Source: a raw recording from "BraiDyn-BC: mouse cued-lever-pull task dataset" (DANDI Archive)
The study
25 water-restricted, head-fixed mice learned over 15 sessions to pull a lever with the right forelimb after a tone for water, while the whole dorsal cortex was imaged. The mice were also imaged at rest and, after training, under anaesthesia during sensory stimulation.

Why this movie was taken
It is one of many resting-state recordings, made after training day 1 with the mouse satiated; nobody chose it for what it shows. Awake male VG1-GC#116 (VGluT1-Cre::Ai162, 102 days old) has GCaMP6s in excitatory neurons, imaged through the intact skull; the signal is population activity, not single cells. No tones or rewards; the lever is free. Left panel: blue-excited fluorescence, fixed contrast. Right panel: blue minus violet dF/F, which reduces blood-flow signals (some remain on vessels), against each pixel's 25th percentile in this clip; black -4.8%, white +31.6%. Olfactory bulbs top, visual cortex bottom, left hemisphere left. The clip is a 59.4 s excerpt, 199 frames about 0.3 s apart, each averaging 9 raw frames, so faster changes are blurred. Scale not recorded. Lever pulls: 5.4, 21.7-22.1, 40.9-41.5, 58.8-59.4 s; lick contacts 23.5-23.7 s. A load sensor recorded body movement: 2 s means 0.2-2.0 times the session average, highest at 24-26 s.

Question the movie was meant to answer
How does activity across the dorsal cortex vary at rest, and does it relate to spontaneous movement?

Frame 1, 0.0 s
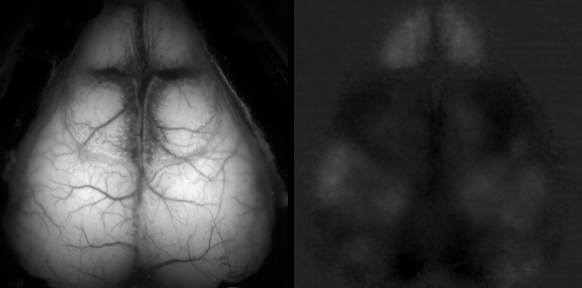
This is the dorsal surface of a living mouse brain, with two olfactory bulbs in front and the paired hemispheres behind, split by the midline venous sinus. Excitatory neurons carry GCaMP6s, which brightens when spiking and depolarisation let calcium in. Each patch pools many cell bodies and their neuropil, and the sensor's decay stretches brief bursts to roughly a second. Frontal areas plan and drive movement, the somatosensory areas behind and lateral to them map the body and whiskers, and retrosplenial and visual cortex lie at the back. Callosal fibres and shared thalamic and neuromodulatory input usually keep the hemispheres in step. In other awake mice, spontaneous movement accounts for much of the resting activity; the recording asks whether that holds here, with no cue or reward.

The cortex starts in a quiet state. Frontal and posterior medial cortex lie at or below their own low baseline, while modest activity remains in lateral and parietal cortex on both sides, strongest in a left lateral patch that is probably whisker or face somatosensory cortex. Both olfactory bulbs are more active than most of the cortex, probably through sniff-driven mitral and tufted cells, although one frame cannot show a breathing rhythm.

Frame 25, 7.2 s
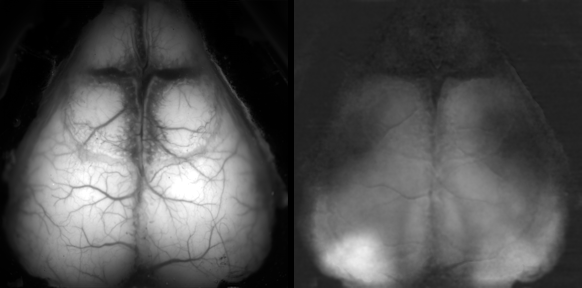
The excitatory network leaves its quiet state and swings within fractions of a second between posterior-led volleys and local states. Visual cortex fires at 0.3 s, then anterior lateral cortex, probably motor or orofacial, takes over on both sides from 1.2 to 2.1 s. A near-global volley at 2.7 s, strongest in left visual cortex, has no pull and falls where recorded body movement is lowest (0.2), so overt movement is a poor explanation. Frontal cortex drops to a deep bilateral low at 3.6 s before another broad volley at 4.8 s. That one precedes the 5.4 s pull, so pull feedback cannot have started it; preparation or an arousal shift could have.

By 5.7 s activity has narrowed to matching patches, probably limb-trunk somatosensory or parietal cortex, at about 10%. Sensory feedback from the pull may contribute, but one pull cannot show that. A third broad volley at 7.2 s includes retrosplenial cortex and peaks in left visual cortex, while anterior lateral cortex stays lower. That asymmetry suggests local or eye-specific drive on top of shared input; vessel residue is too thin to explain it.

The olfactory bulbs peak at 6.0 s but stay low during the volleys at 2.7, 4.8 and 7.2 s, so they probably follow their own, perhaps sniff-related, input.

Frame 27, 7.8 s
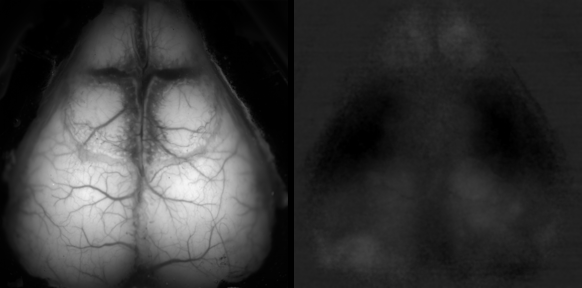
The excitatory network switches off almost as fast as it switched on: the cortex-wide rise collapses within 0.6 s, with the largest drop by 7.5 s. Left visual cortex loses roughly half its signal in that first step and keeps only a faint remnant at 7.8 s. Since calcium clearance and GCaMP6s decay limit how fast the signal can fall, firing must have dropped sharply around 7.2 s, and the sensor's tail here is shorter than the earlier "roughly a second" suggested.

Anterior lateral cortex, already among the less active regions, sinks below its baseline on both sides. That baseline is only the level each region stays under for a quarter of the clip, so a dip below it means unusually low activity, not necessarily active suppression. Its neurons may simply have lost shared excitatory drive, or they may be inhibited; residual blood-flow signal could add to the dip. Weak activity persists in parietal or somatosensory cortex, slightly more on the right. No lever pull marks this collapse.

The olfactory bulbs rise slightly as cortex falls, further supporting partly separate input.

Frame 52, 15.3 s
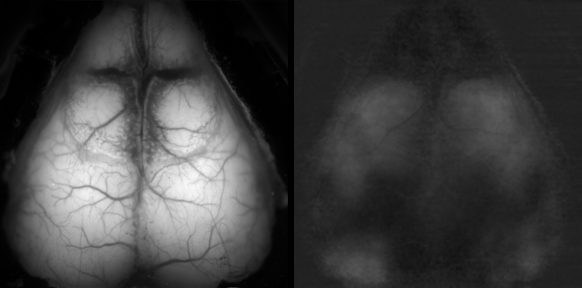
The excitatory network moves through a series of mostly bilateral patterns with no lever pull and little body movement (0.4-0.6 of the session average), so pulls cannot account for this activity. By 10.2 s, lateral bands, probably whisker somatosensory cortex, are active together with medial frontal patches, while the bulbs sit below baseline. In other mice, whisker sensory and motor areas are strongly connected, so whisking is a plausible driver, but it was not recorded.

At 11.1 s visual and posterior lateral cortex lead a near-global volley that is gone by 11.7 s, leaving limb-trunk or parietal cortex lowest. A second near-global volley, at 12.6 s, includes retrosplenial cortex. The network then reverses: from 13.5 to 14.4 s anterior lateral motor and orofacial cortex is strongly active while posterior cortex falls, in places below baseline. Probably shared drive shifts between anterior and posterior networks; orofacial movement is another possibility, though no lick is registered.

Anterior activity dips at 14.7 s and recovers by 15.3 s, when left visual cortex slightly exceeds right. Right visual cortex was ahead at 10.5-12.6 s, so the bias changes sides rather than marking one constant left-sided drive. The bulbs rise only as the 12.6 s volley fades, so they stay partly separate from it.

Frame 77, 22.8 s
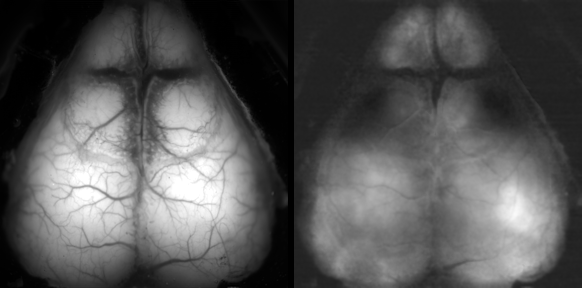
The excitatory network fires two strong posterior volleys and a broader one, falls quiet, then enters a posterior active state around the second lever pull. Visual cortex reaches about 25% on both sides at 15.6 s and 28% at 16.5 s, with most of cortex rising too. By 17.7 s lateral somatosensory cortex is below baseline, but anterior lateral cortex recovers at 18.0-18.3 s and a near-global volley follows at 18.6 s. Only then does cortex go quiet, lowest at 19.5 s.

Posterior cortex starts rising at 21.3 s, before the 21.7 s pull, so preparation, arousal or early movement must have begun it. By 21.9 s posterior cortex, paired limb-trunk patches (about 14%) and both olfactory bulbs are active, strongest in right visual cortex. At 22.8 s the peak has moved to right posterior lateral cortex, probably whisker or adjacent parietal cortex, while medial frontal patches join and anterior lateral cortex stays low. Right-paw feedback should favour the left hemisphere, so it alone does not explain this peak; whisking or wider body movement might.

The bulbs now rise with cortex, consistent with sniffing during arousal.

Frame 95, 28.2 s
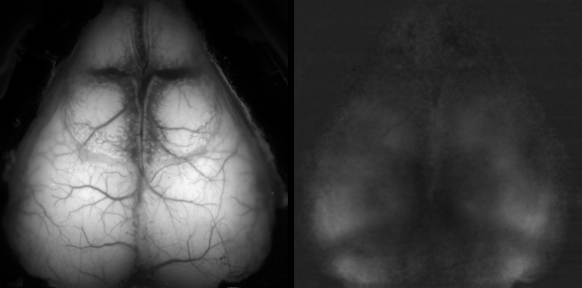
The excitatory network reaches its strongest, most widespread activity so far around the largest body movement, then shuts down in stages. By 23.7 s, during the lick contacts, nearly all dorsal cortex has risen, and the peak comes at 24.0 s; right posterior lateral somatosensory cortex, probably whisker or face area, is strongest, paired limb-trunk cortex reaches about 23%, and medial frontal cortex joins. Anterior lateral cortex rises from its low but stays comparatively weak, so licking alone is a poor explanation. Movement, its sensory feedback and arousal probably combine.

Activity stays high at 24.6 s, but frontal cortex falls sharply by 25.5 s, while the 24-26 s movement average is still highest; that average is too coarse to show which leads. The olfactory bulbs peak at 24.6 s, stay strongly active through 25.5 s and fade between 25.8 and 27.0 s, reaching half their peak about 0.6 s after cortex does, consistent with sniffing that slightly outlasts the cortical peak.

Right lateral somatosensory cortex briefly dips below baseline at 27.3 s, perhaps from reduced drive or residual blood-flow signal. By 28.2 s paired posterior lateral and lateral visual patches are the main activity left, while retrosplenial cortex is low.

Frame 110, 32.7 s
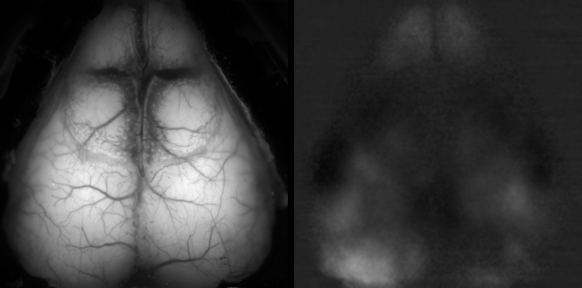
The excitatory network runs down, then starts a second posterior-plus-bulb episode without a lever pull or lick. Left posterior lateral cortex, probably whisker somatosensory or adjacent cortex, briefly strengthens at 28.8 s as lateral anterior areas join. By 29.7 s activity is fading and medial frontal and parietal cortex are low.

By 30.6 s both visual cortices, lateral somatosensory cortex and the olfactory bulbs rise together; visual cortex and bulbs strengthen by 31.2 s while frontal cortex stays weak. This resembles the 21.6 s pattern, so a pull is not required. Recorded body movement more than triples here, from 0.3 at 28-30 s to 1.0 at 30-32 s, so movement with arousal and sniffing probably drives both. The midline sinus brightens at 30.6 s, and vessels look dark at 31.2 s: residual blood-flow or brain-motion signal, not midline neural activity.

By 32.7 s the bulbs and right visual cortex have largely faded, but left visual cortex stays active. Sensor decay should be similar on both sides, so left firing probably lasted longer. Anterior lateral cortex dips below baseline bilaterally, probably through lost drive or inhibition.

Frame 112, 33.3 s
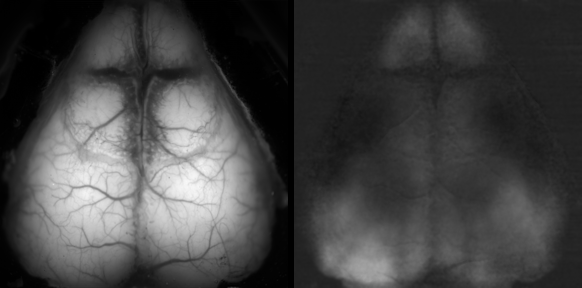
The excitatory network fires one brief posterior burst and is already winding down within about 0.6 s. By 33.0 s left visual cortex reaches the top of the display range. Right visual and both posterior lateral areas, probably whisker somatosensory or adjacent cortex, rise with it, while medial frontal and retrosplenial cortex brighten less. By 33.3 s most of cortex has dropped markedly, so firing was probably concentrated in a few hundred milliseconds. No pull or lick coincides and body movement is modest (0.6); a spontaneous shared volley, arousal or small facial movement could drive it.

Left visual cortex had been declining steadily, from about 20% at 31.2 s to 14% at 32.7 s, and then doubled, so the burst is a new event on top of longer-lasting left firing rather than a continuation of it. Its bilateral spread suggests shared drive added to a local left bias.

Anterior lateral cortex only partly recovers from its dip, then weakens again. The olfactory bulbs turn up slightly as cortex falls, again suggesting partly separate, perhaps sniff-related, input.

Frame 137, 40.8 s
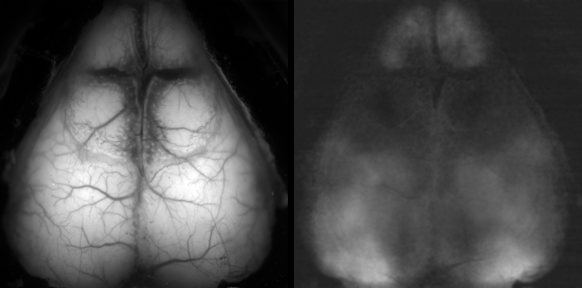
The excitatory network hands activity from posterior to anterior, then builds back through lateral somatosensory cortex into a third posterior-plus-bulb state, this time before a lever pull. By 34.2-34.5 s the posterior burst has gone and frontolateral motor or orofacial cortex is active on both sides, much like the reversal at 14.1 s, while posterior lateral cortex is at its lowest, probably through lost drive or inhibition. At 34.8 s visual cortex fires once more, twice as strongly on the right, while the anterior bands stay on: the two ends can be active together.

Posterior lateral cortex then recovers, the left side from 36.3 s and the right by 38 s. By 38.4 s lateral bands, probably whisker and face somatosensory cortex, are active, strongest on the left, while medial cortex and bulbs stay quiet. Whisking could drive this.

By 39.6 s the bulbs, visual cortex and paired limb-trunk or parietal patches have joined, over a second before the 40.9 s pull, so pull feedback cannot have started this state. Body movement rises from 0.4 to 1.0 in this window, so movement before the pull, with arousal, is the likelier driver. Similar patches at 6.0 s therefore need not reflect pull feedback either. Visual cortex strengthens and the bulbs peak by 40.2 s; the bulbs have slackened by 40.8 s.

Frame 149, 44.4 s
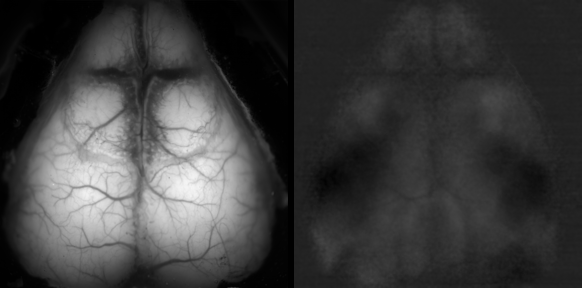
The excitatory network peaks in limb-trunk somatosensory or adjacent parietal cortex during the third lever pull, shuts down, fires a broad volley and then turns toward the front. By 41.4 s these paired patches, already active before the pull, have brightened sharply, more on the right (17 against 13%), and they persist at 42.0 s. Pull feedback may amplify the existing state, but right-paw input should favour the left hemisphere; with body movement at 1.7 times the session average over 40-42 s, bilateral postural movement or arousal fits better.

The olfactory bulbs peak at 42.0 s and fade by 43.2 s. At 43.5 s a volley crosses most of cortex, strongest in right visual cortex and including frontal areas. That volley without the bulbs again indicates partly separate drive.

Activity falls below baseline frontally at 42.3-42.9 s and in lateral somatosensory cortex at 44.1 s. Because the volley lifts nearly all of cortex in between, these are probably two separate lows rather than one wave moving backward; lost drive or inhibition could cause either, and delayed blood-flow residue could contribute. By 44.4 s anterior lateral motor or orofacial cortex recovers while posterior cortex stays low, as at 14.1 and 34.5 s, which makes a recurring pattern more likely.

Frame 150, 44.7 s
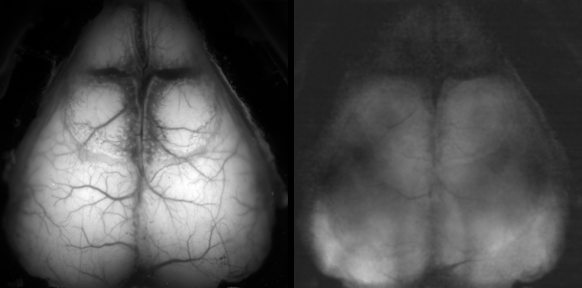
The excitatory network ignites almost everywhere within one 0.3 s frame, with no lever pull or lick to trigger it. Both visual cortices and the posterior lateral margins jump most, visual cortex somewhat more strongly on the left, while medial frontal, limb-trunk or parietal, and retrosplenial cortex rise more moderately. Blood-flow changes are usually too slow for such a jump, so a synchronous volley of firing is more likely, probably from shared thalamic, callosal or arousal-related drive. Body movement is low (0.5 of the session average), so whole-body movement is a poor explanation; small face or whisker movements remain possible.

Lateral somatosensory cortex, the most depressed region at 44.4 s, climbs only to around baseline on both sides. Its neurons probably receive some of the shared drive but start from a suppressed state, or get less input. The olfactory bulbs fade slightly as cortex rises, so this burst is unlikely to be sniff-driven.

Anterior lateral cortex had already begun to recover before the volley, as it had before the volleys at 15.6 and 18.6 s, so anterior activity can lead into a volley as well as follow one.

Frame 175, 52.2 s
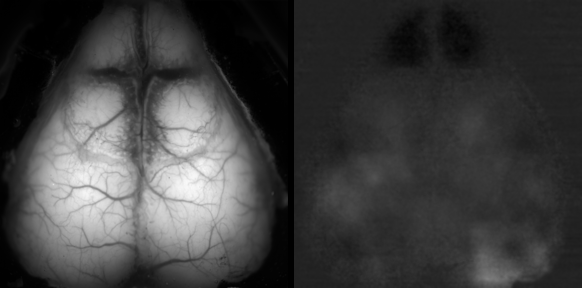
The excitatory network holds an anterior state after the posterior volley, fires two more volleys, returns to the anterior state and then breaks into local patches, all without a pull or lick. From 45.3 s frontal and anterior lateral motor or orofacial cortex stays active at about 6-7% while lateral somatosensory and visual cortex sink to or below baseline.

A volley at 47.4 s peaks in right visual cortex (27 against 18% on the left), and one at 48.3-48.6 s is broader and even on both sides. In both, paired limb-trunk or parietal patches are largely spared, probably through weaker drive or local inhibition. The anterior phase then returns: at 48.9-49.2 s anterior lateral cortex is at 8-9% while lateral somatosensory and limb-trunk cortex falls to or below baseline. The switch toward the front therefore follows this volley too.

By 50.1 s anterior lateral cortex has gone low, and limb-trunk patches, the bulbs and right visual cortex are active; the patches last to about 52 s, stronger on the left at 51.0 s. Postural movement could drive them, but a pull did not.

By 52.2 s right visual cortex dominates, again suggesting local or eye-specific drive. The bulbs fall well below baseline, perhaps as sniffing subsides.

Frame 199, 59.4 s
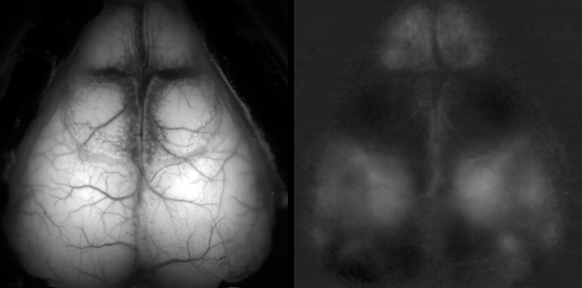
The excitatory network fires three more volleys, holds a long anterior state, then hands activity back to limb-trunk somatosensory or adjacent parietal cortex around the fourth lever pull. A near-global volley at 52.8 s leaves frontal and anterior lateral cortex below baseline until about 54.0 s. Posterior-led volleys at 54.9 and 56.4 s follow, stronger in right and then left visual cortex, although recorded body movement is low (0.4). Bilateral anterior lateral motor or orofacial bands stay at 7-11% between and after them, through 57.3 s, so this anterior state persists alongside volleys rather than only following them.

By 58.2 s these bands fade while paired limb-trunk patches rise, before the 58.8 s pull; preparation, postural movement or arousal could start this. The patches strengthen to about 10% on the left and 13% on the right during the pull, while body movement averages 1.4, so bilateral body movement fits better than right-paw feedback alone. The bulbs jump from near baseline to 8% in one frame at 58.8 s, perhaps with sniffing, while visual cortex stays mostly low.

Limb-trunk patches thus rise around all four pulls, and also at 50-52 s without one: movement probably shapes this part of resting activity, yet pulls explain only part.

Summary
Excitatory neurons across dorsal cortex fire in shared, mostly bilateral patterns that change within about a second, probably through thalamic, callosal and neuromodulatory coupling; calcium entry brightens GCaMP6s. Three kinds of activity alternate. First, brief posterior-led or near-global volleys, strongest in visual cortex, recur throughout (2.7, 4.8, 7.2, 11.1, 12.6, 15.6, 16.5, 18.6, 33.0, 43.5, 44.7, 47.4, 48.3, 52.8, 54.9 and 56.4 s) and mostly collapse within about 0.6 s. Second, anterior lateral motor or orofacial cortex stays active on both sides for up to a few seconds, often between volleys (1.2-2.1, 13.5-14.4, 34.5-35.4, 45.0-47.1, 48.9-49.2 and 55.2-58.2 s). Third, the olfactory bulbs rise with limb-trunk somatosensory or parietal cortex and often visual cortex, around all four pulls and at 30.6 and 50.1 s. Activity was most widespread around the licks and largest body movement, peaking at 24.0 s. Falls below baseline, as in lateral somatosensory cortex at 44.4 s, mark each region's quieter quarter of the clip; lost drive, inhibition and some blood-flow residue could all contribute.

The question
The movie answers partly. Resting activity clearly varies, between volleys, anterior states, limb-trunk-plus-bulb states and near-quiet (19.5 s). Its relation to movement depends on the region. Across 2 s windows, body movement correlates best with the olfactory bulbs (r = 0.84) and limb-trunk cortex (0.83), still 0.71 and 0.73 without the largest bout, but not with anterior lateral cortex (-0.23); two other mice recorded at rest show the same order. Limb-trunk patches rise around every pull, and before the pull at 21.3, 39.6 and 58.2 s, so pull feedback does not start them. The volleys fall in windows of 0.2-0.8 times average movement, so much of the fast variation occurs without large movement. In other awake mice too, paw areas rise with locomotion while anterior lateral cortex fluctuates most at rest [PMC10592480]. Four pulls, a 2 s movement average and no whisker, face or pupil record cannot establish cause or exclude small movements.

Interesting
1. Anterior lateral cortex is active between and after many volleys (14.1, 34.5, 45.6, 49.2, 57.0 s) but not after those at 7.2 or 52.8 s. This could be competition between networks, a low-arousal rhythm or orofacial movement. The pattern is well supported; its cause is not. Test: detect these phases across all rest recordings with face video and pupil, then silence anterior lateral cortex.

2. Visual cortex changes its stronger side: left at 2.7, 7.2, 33.0 and 56.4 s, right at 21.6, 47.4 and 52.2 s. Eye-specific input or local excitability could do this. I am confident of the asymmetry and unsure of its source. Test: track both eyes and repeat in darkness.

3. The bulbs follow body movement closely yet stay low during most volleys, and are unrelated to mean cortical activity outside the largest bout. Sniffing linked to movement or arousal may drive them; this is moderately likely, since bulb output activity in other awake mice follows sniff bursts even in clean air [PMC3610170]. Test: record breathing and pupil, then compare bulb-cortex coupling with and without nasal airflow.

